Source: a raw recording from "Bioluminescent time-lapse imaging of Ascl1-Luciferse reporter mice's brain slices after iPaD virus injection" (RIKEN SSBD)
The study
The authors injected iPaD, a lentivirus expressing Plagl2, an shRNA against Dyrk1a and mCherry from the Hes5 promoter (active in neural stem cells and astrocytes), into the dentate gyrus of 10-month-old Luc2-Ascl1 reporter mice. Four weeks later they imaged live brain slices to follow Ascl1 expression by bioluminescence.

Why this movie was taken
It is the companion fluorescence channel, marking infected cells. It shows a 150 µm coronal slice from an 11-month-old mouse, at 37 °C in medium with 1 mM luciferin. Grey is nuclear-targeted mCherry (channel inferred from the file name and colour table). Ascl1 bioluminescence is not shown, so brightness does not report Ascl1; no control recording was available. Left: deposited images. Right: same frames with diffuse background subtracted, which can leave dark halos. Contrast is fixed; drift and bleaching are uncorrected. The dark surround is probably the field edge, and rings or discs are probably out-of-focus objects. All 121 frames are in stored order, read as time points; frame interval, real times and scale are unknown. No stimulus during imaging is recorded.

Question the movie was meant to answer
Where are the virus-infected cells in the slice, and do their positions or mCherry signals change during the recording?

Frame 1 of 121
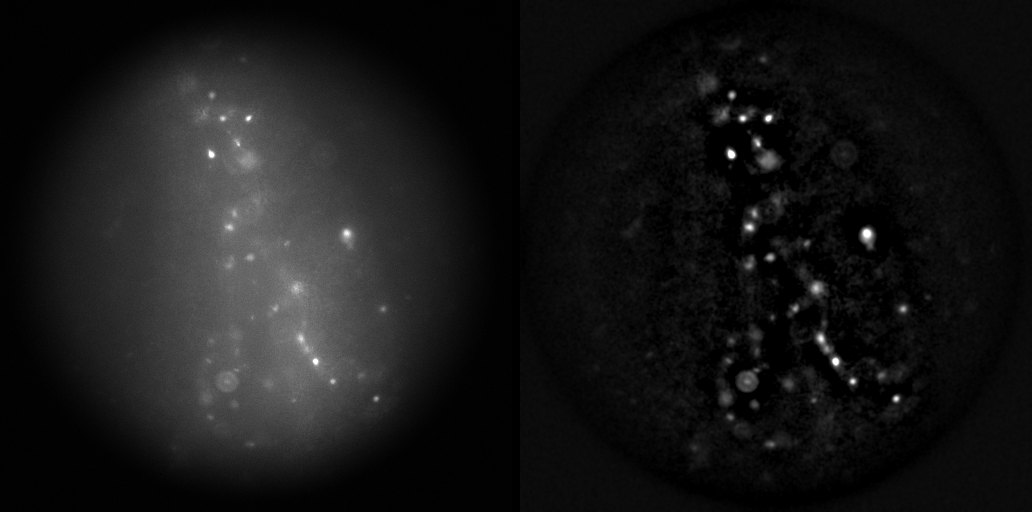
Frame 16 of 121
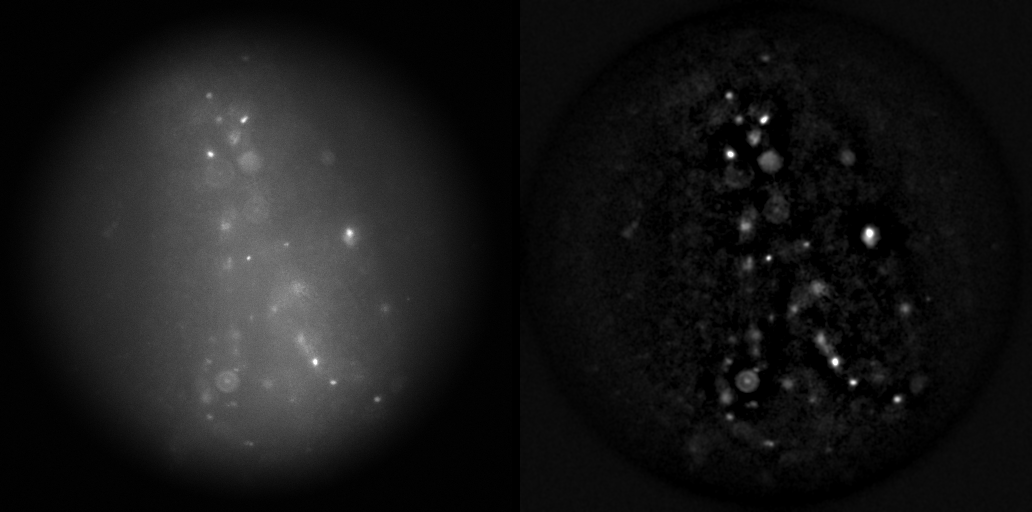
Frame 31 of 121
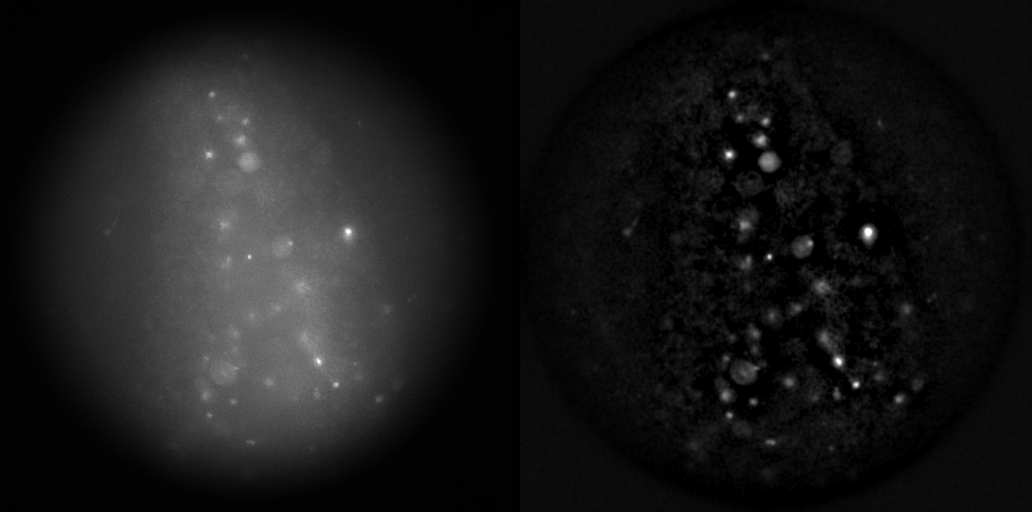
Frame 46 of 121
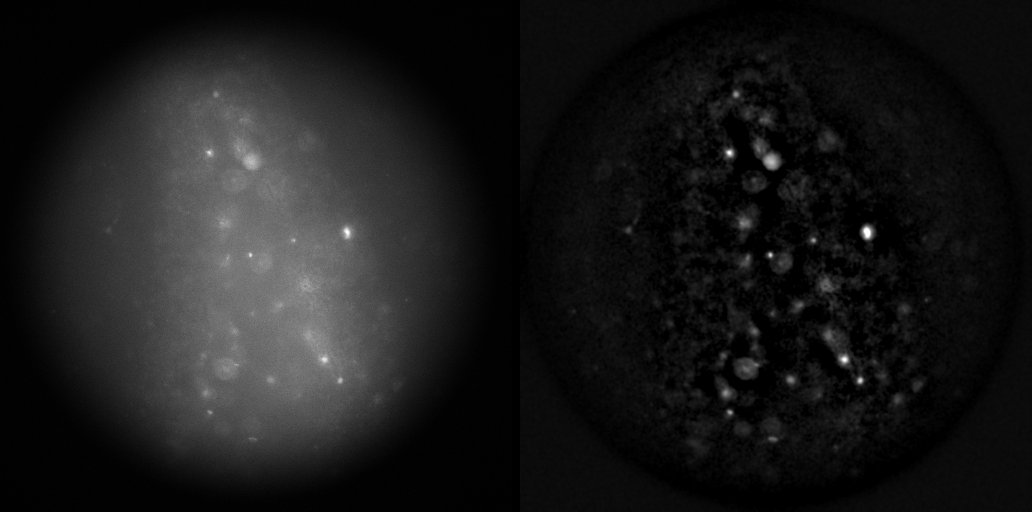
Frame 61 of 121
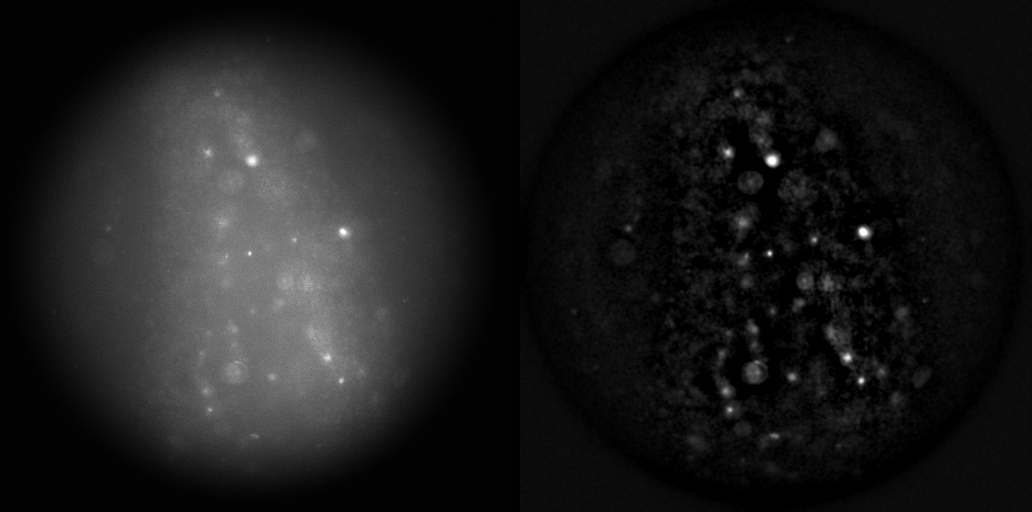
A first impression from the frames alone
Band and oblique chain spread apart by roughly a fifth to a third, while the flank beyond the chain narrows. Seen: three cross-band pairs separate. The two sharp mid-field spots widen by about a fifth. The left upper nucleus and its disc-shaped neighbour, and a mid-band nucleus and the blurred upper-chain cell, widen by about 30%. These are rough contact-sheet estimates, and the last two pairs include blurred centroids. Most widening happens by about frame 61, with little afterwards. The isolated bright cell moves the opposite way, toward the chain, so rigid drift and uniform magnification fail. The notes report only about 4% shortening along the band. Inference: the strip stretches crosswise while its flank is compressed, as in local swelling, flattening or relaxation of a cut slice; cells at different depths shearing past one another could look similar. If real, the tissue deforms anisotropically around anchored infected cells.

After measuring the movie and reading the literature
Brain slice stretches in one strip, squeezes beside
While one living brain slice was filmed, labelled cells on either side of a central strip moved apart by roughly a tenth to a fifth and cells just beyond it drew closer, most likely because the cut slice was warping, although a single focal plane cannot rule out layers sliding at different depths.

The tests that would settle the cause could not be run: there is no z-stack, bead or dye channel, control slice or second movie. What follows describes one slice.

Labelled cells on the two sides of the central strip move apart while cells beyond the chain come closer. Between frames 3 and 61, 26 of 26 band-to-chain pairs widen (median 12%) and 0 of 17 chain-to-flank pairs do (median -12%); these pairs share 19 spots. The cleanest pair, two sharp mid-field spots, goes from 39.0 to 46.8 px and stops, and does the same on images without background subtraction. The other two pairs named by the first reader widen by 22-26%, but each includes a blurred object.

In the mid-field, sideways shift is graded: eight sharp automatic tracks give 15% strain, r2 0.99, and five in the flank give -16%. Intermediate cells move by intermediate amounts, which suggests stretch instead of two sliding blocks.

Several measurements limit this. My first fit, r2 0.98 on 14 chosen spots, was flattering. Without selection, strip strain is 8-11% with r2 0.40-0.56. Including the upper field it weakens further, sharp flank tracks over the larger area are not significant (p 0.21), and one sharp spot moves the wrong way. A smooth field captures only about half of the sideways variance. The claim is therefore confined to the middle and lower field.

Timing also needs correcting: little happens before frame 19, and slow widening continues after 61.

Uniform swelling, magnification and drift fail, and average area does not measurably grow. Injected spots exclude tracker bias. The best account is passive, uneven deformation of a cut slice, at about 65%. Cells fade or sharpen as tissue also moves vertically, so the single-plane projection could itself produce part of the pattern through depth shear or flattening of a tilted strip. Spot width does not predict the residuals, but that is a weak test. Anchoring around infected cells is unsupported, and reading the strip as soft hilus (PMC4852636) is inference from shape.

The nearest opened paper, PMC6305551, shows deprived cortical slices carrying cells sideways and out of focus. Untreated slices also swell (PMC10406937). What remains new is side-by-side stretch and compression inside one slice, unreplicated; the source paper could not be read. The practical message: separations and brightness in this movie partly reflect warping and focus change, so correct for non-rigid motion before reading them as cell behaviour.

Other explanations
1. Depth-dependent shear, about 20%. For: single focal plane; focus changes; neighbours differing by 4-7 px over about 25 px; sharp outlier (318,212); a smooth in-plane field leaves about half the variance. Against: graded shift in the mid-field sharp tracks (8 sharp, r2 0.99); residuals unrelated to spot width (rho 0.23, p 0.11) or width change (rho -0.07, p 0.61), but width is a weak depth proxy. Not excluded.

2. Foreshortening as a projection effect: a tilted strip flattens and the flank steepens, about 10% as the main cause. For: opposite signs, patterned focus change. Against: D-E alone would need about 34 degrees of initial tilt, about 26 px of depth, yet both stay sharp; depth of field and scale are unknown.

3. Uniform swelling, magnification or rigid drift: rejected. A similarity fit hardly improves on translation (rms 6.31 to 6.23 px) and strip and flank have opposite signs.

4. Independent migration of tracked cells: unlikely as the main cause, because 26 of 26 and 0 of 17 pairs agree in sign and mid-field shifts are graded. It could explain single outliers. The large rings wander on their own.

5. Processing artefact: rejected for the strip and for ch3-s2, which repeat on unsubtracted images and with injected spots. Blur remains a weakness for R1, R2 and R3.

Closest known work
NEAREST: PMC6305551 (opened at passages): 400 um rat cortical slices after oxygen-glucose deprivation. Same: labelled cells carried in x-y and out of focus by mass tissue movement. Differs: provoked; slice-border expansion, thickness 115%, about 30% volume gain; borders stayed immobile in control conditions. What is left as new: side-by-side stretch and compression inside one hippocampal slice, with no net expansion measured, in one unreplicated movie.

PMC10406937 (opened at passages): acute mouse coronal slices swell after cutting (volume factor 1.3 at 4 h). Same: untreated slice changes shape. Differs: whole-slice area, assumed roughly isotropic, 400 um at 4 C.

PMC4852636 (opened at passages): rat hilus (49 Pa) and subgranular zone (58 Pa) softer than granule cell layer (115 Pa). A possible reason for uneven strain; no deformation over time.

PMC6494885 (opened by keyword, no match): not informative.

PMC7722644, PMC3179506 (not opened, search openings only): slice live imaging; no strain field in the openings.

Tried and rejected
Rigid drift, uniform magnification and a single affine strain do not fit. Moving illumination, duplicate frames and saturation, tracker bias and background subtraction do not explain it. My own first fit (r2 0.98) used chosen spots and a window chosen after seeing the tracks; refitted without selection it drops to r2 0.40-0.56, and the pattern is confined to the middle and lower field. C and the bright cell change focus or shape and were not used as primary evidence. Spot width as depth proxy gave no significant relation, a weak test. Literature searches on hippocampal swelling patterns and slice strain found nothing closer.

